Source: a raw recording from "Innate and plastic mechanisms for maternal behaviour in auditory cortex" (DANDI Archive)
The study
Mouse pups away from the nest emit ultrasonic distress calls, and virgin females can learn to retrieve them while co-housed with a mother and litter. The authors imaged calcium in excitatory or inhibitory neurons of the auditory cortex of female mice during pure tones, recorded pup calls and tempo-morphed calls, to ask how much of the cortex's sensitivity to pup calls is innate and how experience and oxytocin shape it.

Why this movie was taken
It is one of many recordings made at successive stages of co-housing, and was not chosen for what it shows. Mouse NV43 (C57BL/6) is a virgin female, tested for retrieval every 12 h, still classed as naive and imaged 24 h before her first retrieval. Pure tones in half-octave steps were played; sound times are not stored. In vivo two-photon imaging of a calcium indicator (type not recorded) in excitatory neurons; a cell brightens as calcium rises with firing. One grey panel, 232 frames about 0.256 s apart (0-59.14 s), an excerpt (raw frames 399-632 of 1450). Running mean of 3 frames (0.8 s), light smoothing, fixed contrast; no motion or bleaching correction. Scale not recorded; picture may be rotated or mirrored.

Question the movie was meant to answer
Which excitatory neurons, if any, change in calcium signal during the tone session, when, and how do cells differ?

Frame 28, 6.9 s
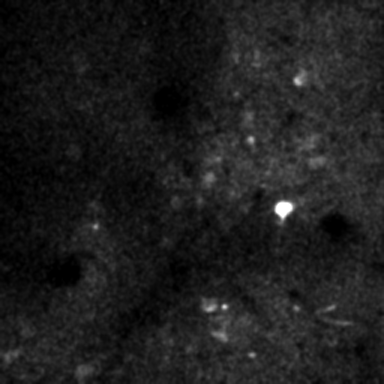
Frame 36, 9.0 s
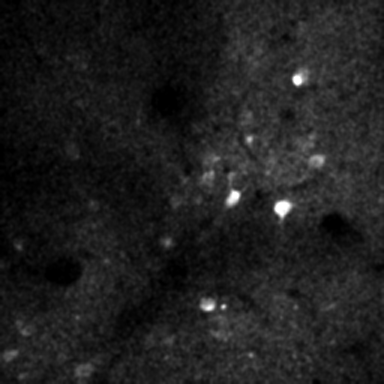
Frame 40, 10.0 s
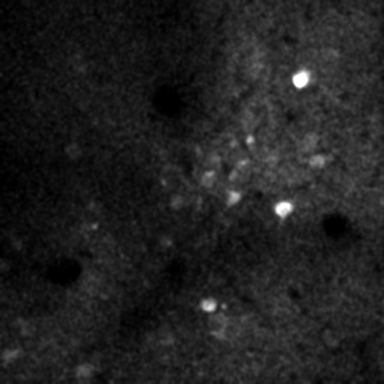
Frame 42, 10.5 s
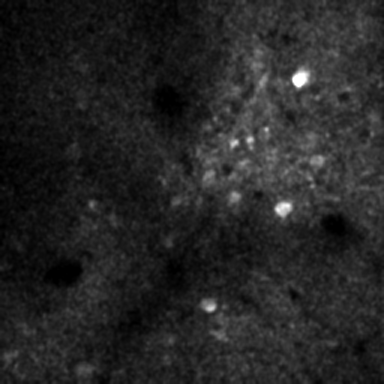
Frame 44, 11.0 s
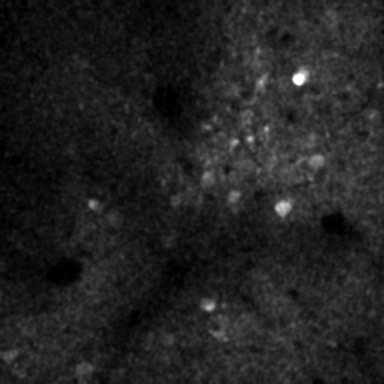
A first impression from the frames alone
A late group returns 1-3.5 s after the same presumed tone in both cycles. Seen: after the band rise near 5.4 s, the pinpoint spot and thin neurites light by 6.7-6.9 s, the compact cell climbs from 6.9 to 7.9 s and a ring-shaped cluster neuron rises from 8.4 s. After the matching rise near 51.5 s, a spot beside the compact cell and thin neurites in about the same place show at 54.0-55.6 s, the compact cell rises from about 53.3 s, and the cluster soma brightens around 54-55 s. By position the ring-shaped neuron and the rounded soma seem to be one cell. My notes dismissed both groups as spontaneous because they fall between tone times. Inference: this could be delayed, offset-like or recurrent activity locked to one tone. The compact cell also rises at many other times, so coincidence is a serious alternative.

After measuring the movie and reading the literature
One neuron's likely branches light late after one tone
In one mouse's hearing cortex, a few fine branches, probably of a single nerve cell, brightened almost two seconds after the same presumed tone on all three occasions we could see, but they also brightened five times elsewhere, and the cell bodies said to join them did not follow that tone specifically.

The decisive test, folding about eight tone cycles, could not be run: 59 s of each recording was available, so there are three occasions. On all three, a set of fine branches lit at the same point of the tone cycle. That is 3 of 3 occasions, but only 3 of the set's 8 detected events.

Onsets of active structures cluster every 20 frames and evoked patterns repeat best at 180 frames, 46.08 s, as nine tones 5.12 s apart would give. Tone times are inferred.

Below the dark band, three spots and two neurites rose as one, about 1.9 s after the fast responders to one presumed tone. Their shared time course suggests branches of one neuron outside the plane; that identity is inferred. One cycle later all five returned at about a quarter of the strength, above 400 silent patches, in the same places. The predicted start was the best of 161. Removing motion by regression left this event unchanged.

The same mouse's later session gives the strongest support. Raw frame numbers predicted an event near index 112, and the tone-evoked signal gave the same alignment. A matching spot, rod and lower spot lit there, the largest of five events. With spots chosen while ignoring that window, the predicted start was the best of 206. Two of three spots carried it; the third failed. Group half-rise was phase 26.9, 27.3 and 26.4 frames on the three occasions.

Several measurements weaken this. Ignoring amplitude, the joint chance of such timing is about 0.006, between 0.002 and 0.011 by tolerance. Four smaller later-session events and one in the main movie fall elsewhere; the latter follows another tone slot at a similar lag, during a movement. Pattern matching in the later session tied the target with another event. The planes differ in depth.

The rest of the claimed group fails. The compact cell rises as much in 28% of later windows. The cluster soma is two cells: the flashing one did not return, and the ring cell is active at other phases. No recurrent ensemble is shown.

Running averages and smoothing cannot create an event one cycle later or in another file, though the short excerpt may have caught favourable cycles. Cause is untested: offset, sequence position, arousal and chance remain open. The paper could not be opened. The nearest result opened is selective OFF responses in mouse auditory cortex (PMC8057817). What is left as new is one branch set's long delay, kept across two sessions in one mouse.

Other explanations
1. Spontaneous firing that happened to fall at the same phase (about 25%). For: 5 of 8 events at other phases, a fourfold amplitude difference. Against: joint timing chance 0.006 at a 2-frame tolerance. That tolerance was set after seeing the data, although the target phase in the later session was computed before looking at it.

2. A late response to tones in general rather than to one tone (not excluded). For: the third main event peaks 2.8 s after another slot, as do the target events (2.6-2.8 s). Against: locking of all 8 events to the 20-frame grid is not significant (R 0.48, p 0.16), but n is small.

3. Movement, arousal or focus shift (about 10%). For: 0.95 px excursion at 6.9 s and another at 43.3 s; correlation 0.24 outside the first event. Against: still plane in the later session, motion regression and matched frames, signal outlasting the excursion. Sound-evoked arousal without brain shift is untested.

4. Offset response. Not excluded, because tone duration is unknown; it would need a tone of about 1.5 s or longer.

5. Response to, or prediction of, a position in the fixed sequence. Not excluded; the order never varies.

6. Branches of the bright soma (283,208). Unlikely: it also responds to the previous tone and half-rises about 1 s earlier.

7. Recurrent group with the compact and cluster cells. Not supported.

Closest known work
Nearest: PMC8057817 (passages opened). Stimulus-selective OFF responses in awake mouse auditory cortex by two-photon imaging. Same: late, selective, mouse, passive listening. Differs: tied to known sound offsets, large cell populations. Left as new: a delay of about 1.9 s in one branch set, kept between two sessions, without a known offset to explain it.

PMC7431571 (passages opened). Post-stimulus firing in passively listening marmosets, hundreds of ms and in some cases over a second. Differs: species, spikes, no session repeat in the passages read.

PMC5043382 (passages opened). Off-response field for 7 s tones in anesthetized mice, with two-photon confirmation. Differs: long tones, offset-locked.

PMC9233502 (passages opened). Tone-evoked calcium in L2/3 tuft and basal dendrites of auditory cortex in anesthetized mice. Differs: no delayed response in the passages read.

PMC8387235 (passages opened). Related retrieval study; electrophysiology with 50 ms tones, a hint only about tone length here.

PMC8169109 (abstract only). Mouse auditory cortex active early in the delay of a memory task. Differs: trained task.

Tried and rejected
- Compact cell and ring cell as members of a locked group: not specific.
- 'Ring-shaped neuron and rounded soma are one cell': two cells about 90 px apart.
- Motion as the whole cause.
- Repeated or spliced frames: none. The 3-frame running mean blurs onsets by about one frame and the smoothing joins neighbouring pixels, but neither can create an event 180 frames later or in another file. One optical plane can make one neuron's branches look like separate cells, and probably does here. The 59 s excerpt limits the test to 3 occasions and could by luck have caught the favourable ones.
- Saturation: bright soma clips (66%), pinpoint spot 18%, neurite A none; the first-to-second amplitude ratio is slightly understated.
- Joint p near zero: withdrawn, since those later-session ROIs came from the target window. Replaced by checks.
- Whole-pattern matching gave a tie, so it identifies the set but not the phase.
- Main coordinates used unchanged in the later session: modest rise at 2 of 5 process ROIs, because of a local shift and a different depth.

